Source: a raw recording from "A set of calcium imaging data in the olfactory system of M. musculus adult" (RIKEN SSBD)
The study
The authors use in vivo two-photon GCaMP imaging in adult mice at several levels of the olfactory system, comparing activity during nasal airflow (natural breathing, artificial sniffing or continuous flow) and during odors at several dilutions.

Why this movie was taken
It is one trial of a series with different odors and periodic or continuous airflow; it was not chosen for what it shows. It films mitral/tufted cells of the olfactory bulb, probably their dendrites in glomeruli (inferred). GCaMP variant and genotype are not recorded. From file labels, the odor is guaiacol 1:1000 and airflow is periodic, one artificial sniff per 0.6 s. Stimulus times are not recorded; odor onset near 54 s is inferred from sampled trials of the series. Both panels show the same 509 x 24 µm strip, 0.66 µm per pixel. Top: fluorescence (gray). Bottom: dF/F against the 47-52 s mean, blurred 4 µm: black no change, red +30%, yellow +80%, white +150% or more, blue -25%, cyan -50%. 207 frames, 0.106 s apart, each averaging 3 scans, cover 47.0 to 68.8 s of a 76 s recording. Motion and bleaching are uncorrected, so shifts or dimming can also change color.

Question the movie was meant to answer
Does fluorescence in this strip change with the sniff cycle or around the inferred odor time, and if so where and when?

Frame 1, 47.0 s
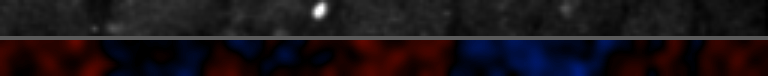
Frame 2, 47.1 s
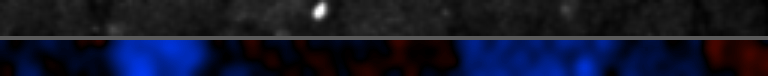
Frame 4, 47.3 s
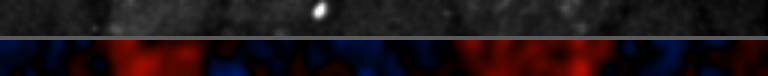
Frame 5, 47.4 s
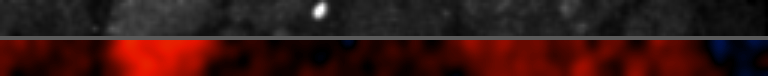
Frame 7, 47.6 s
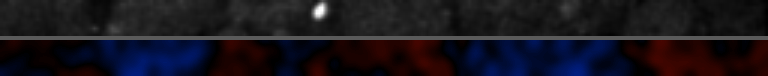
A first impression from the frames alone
A territory whose calcium is nearly opposite in phase to the other glomeruli over the sniff. Seen: this territory tends to be raised when the patch and broad territory are at their troughs (47.1, 50.7, 51.3, 52.0, 53.1 s, and again at 62.6, 66.3 and 66.9 s) and at or below average when they peak (47.4, 54.7, 61.3, 66.0 s). The notes treat sniff timing as small delays of 0.05-0.1 s, but this looks closer to half a cycle. It also rules out uniform brightness change as the cause of the rhythm. In other work mitral and tufted cells can prefer different phases of the sniff, and feedforward inhibition can delay one group. Inference: the airflow pulse may first suppress this territory, with rebound between sniffs, or its drive may come with exhalation or the end of the pulse. During odor it is often slightly raised at the others' peaks (55.7-56.9 s), but scattered light from the very bright neighbour could do that.

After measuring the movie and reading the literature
Bulb edge brightens when its neighbours dim
In one strip of a mouse smell centre driven by puffs of air, most patches brighten at similar times in each puff cycle, but one dim edge patch weakly does nearly the opposite before odor in four of four trials; this was not detected in two trials with steady air.

What could not be tested comes first: there is no airflow trace, voltage recording or inhibition block, so the cause of this rhythm is unknown; and all six movies show one strip, apparently of one mouse.

What is seen is solid but small. With pulsed air, most of this strip of olfactory bulb brightens and dims about 1.67 times a second before odor. A dim zone at the right end runs against it in 4 of 4 periodic trials, at 1.5-3.7% dF/F and -158 to -128 degrees from the broad territory. It is within 13 degrees of exactly opposite to the strongly modulated patch in 4 of 4, but only 109-130 degrees from the middle territory, so 'opposite to the other glomeruli' should be narrowed. The main movie is the weakest of the four and marginal alone. The zone is about 30-35 um wide.

Under continuous air the rhythm was not detected in 2 of 2 trials. Their upper bounds exclude the three larger periodic amplitudes, but one bound, 2.19%, does not exclude the main movie's 1.50%.

Neighbour light has the wrong sign, and correcting for it strengthens the rhythm. Measured sideways motion predicts over a hundredfold less. Inhibition by the two guaiacol-responsive territories, or detector undershoot, should grow when guaiacol drives them; with continuous air they swing 48-49% while the zone shows 0.8-1.1±0.4% with no consistent lag. Averaging three scans and a 4 um blur can damp the rhythm or smear its border but not reverse it. Axial movement and haze from unseen structures are only partly excluded.

One result cuts against a fixed opponent. After acetophenone the left and middle territories swing to a late phase, and in 2 of 2 trials the zone is within 18 degrees of them. It still lags the broad territory by 99 and 113 degrees there, but it is no longer opposite to its fellows. After guaiacol, in 2 of 2 trials, it stays opposed to the patch (156, 165 degrees).

The reader's mechanism, suppression by each pulse with rebound, fits the patch-reversed phase and the zone's 8-10% dimming during acetophenone, but late excitation fits as well, and the post-acetophenone result favours it somewhat. I give them equal odds.

The nearest paper I opened, PMC7378796, reports tufted and mitral cells locked to different sniff phases; PMC6597857 reports calcium suppression locked to clean-air inhalation in a minority of cells. The probable source, Iwata et al. 2017, was not openable. What remains new is one bordered territory with a continuous-flow comparison: a repeated example of a known kind.

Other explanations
1) Late excitation. About 0.35. For: after acetophenone the left and middle territories swing to about -95 to -143 deg at 25-40%, near R's phase, and R joins them. Against: R is suppressed on average during acetophenone.
2) Out-of-focus light from another structure. About 0.15; not excluded. For: after acetophenone, quiet regions carry a 1-2% reversed signal and R matches the left and middle phase. Against: those territories lie far across the strip and pre-odor differ from R by 109-160 deg.
3) Inhibition from the two guaiacol-responsive territories. About 0.05. Under guaiacol with continuous flow they swing 48-49% at 1.65 Hz while R is 1.07±0.43 and 0.82±0.41%, with inconsistent lag to the patch (117, -61 deg). In periodic guaiacol the glomerulus's absolute modulation rises about fivefold; R goes 1.8 to 2.9 and 3.7 to 2.0. Other airflow-driven sources remain open.
4) Detector undershoot: rejected by the same numbers.
5) Motion. Lateral: predicts at most 0.02 units against 1.8-4.9. Axial: partly excluded (spot gain change at most 0.42%, but the spot is far from R). About 0.08.
6) Blood-volume change: not tested, about 0.05.
7) Noise or display scaling: rejected by four of four pre-odor repeats, though movie 39 alone is marginal.

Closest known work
Nearest opened: PMC7378796 (passages). Tufted and mitral cells in anesthetized mice lock to different sniff phases (95% intervals 2.75-5.63 rad TCs, 0.83-2.66 rad MCs); MC calcium peaks spread broadly. Same: widely separated airflow-locked phases without odor. Different: cells grouped by type, natural sniffing. Left as new: a bordered dim territory beside other glomeruli, with a continuous-flow comparison, in one field.
PMC6597857 (passages): GCaMP6f suppression locked to clean-air inhalation in 21 of 231 superficial tufted and 2 of 89 mitral cells. Same: the proposed suppression. Different: somata, slower inhalation.
PMC8059884 (passages): inhalation occasionally lowered glomerular glutamate, likely from clean air. Different: glutamate sensor.
PMC5179112 (passages): respiration-linked firing then inhibition in M/T cells; electrophysiology and modelling.
PMC3432043 (passages): positive and negative respiration-linked membrane oscillations, rat.
PMC7485133 (passages): review, tufted early and mitral later.
Iwata et al. 2017: closest by topic, not opened.

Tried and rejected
Rejected: uniform brightness change; noise peak; measured lateral motion; undershoot or inhibition by the guaiacol-responsive territories; one-frame lag.
Measurements against the reading: movie 39 marginal alone, one third at 0.5%; movie 37's upper bound overlaps movie 39; R is in phase with left and middle after acetophenone in 2 of 2 trials; only 109-130 deg from middle pre-odor; one sub-block in movie 35 at -101 deg; during guaiacol R minus patch is -113 and -135, not 180. During acetophenone R is -28 and -25 deg from the almost silent patch (2.0, 1.7%), where patch phase is weakly defined.
Not claimed: coupling of R to the glomerulus during guaiacol (slopes -0.041±0.012, -0.023±0.013, +0.019±0.009, -0.011±0.010); odor excitation of R (+2.6, +2.8% in 39 and 38, absent in 40 and 37).
Processing: each frame averages 3 scans at 0.106 s, about 5.7 frames per cycle, which damps but cannot reverse a 1.67 Hz rhythm. The 4 um blur mixes only the border. The fixed 47-52 s baseline and unsubtracted detector offset scale amplitude, not phase. The gray panel agrees but shares the raw data. Single-scan data were not available.

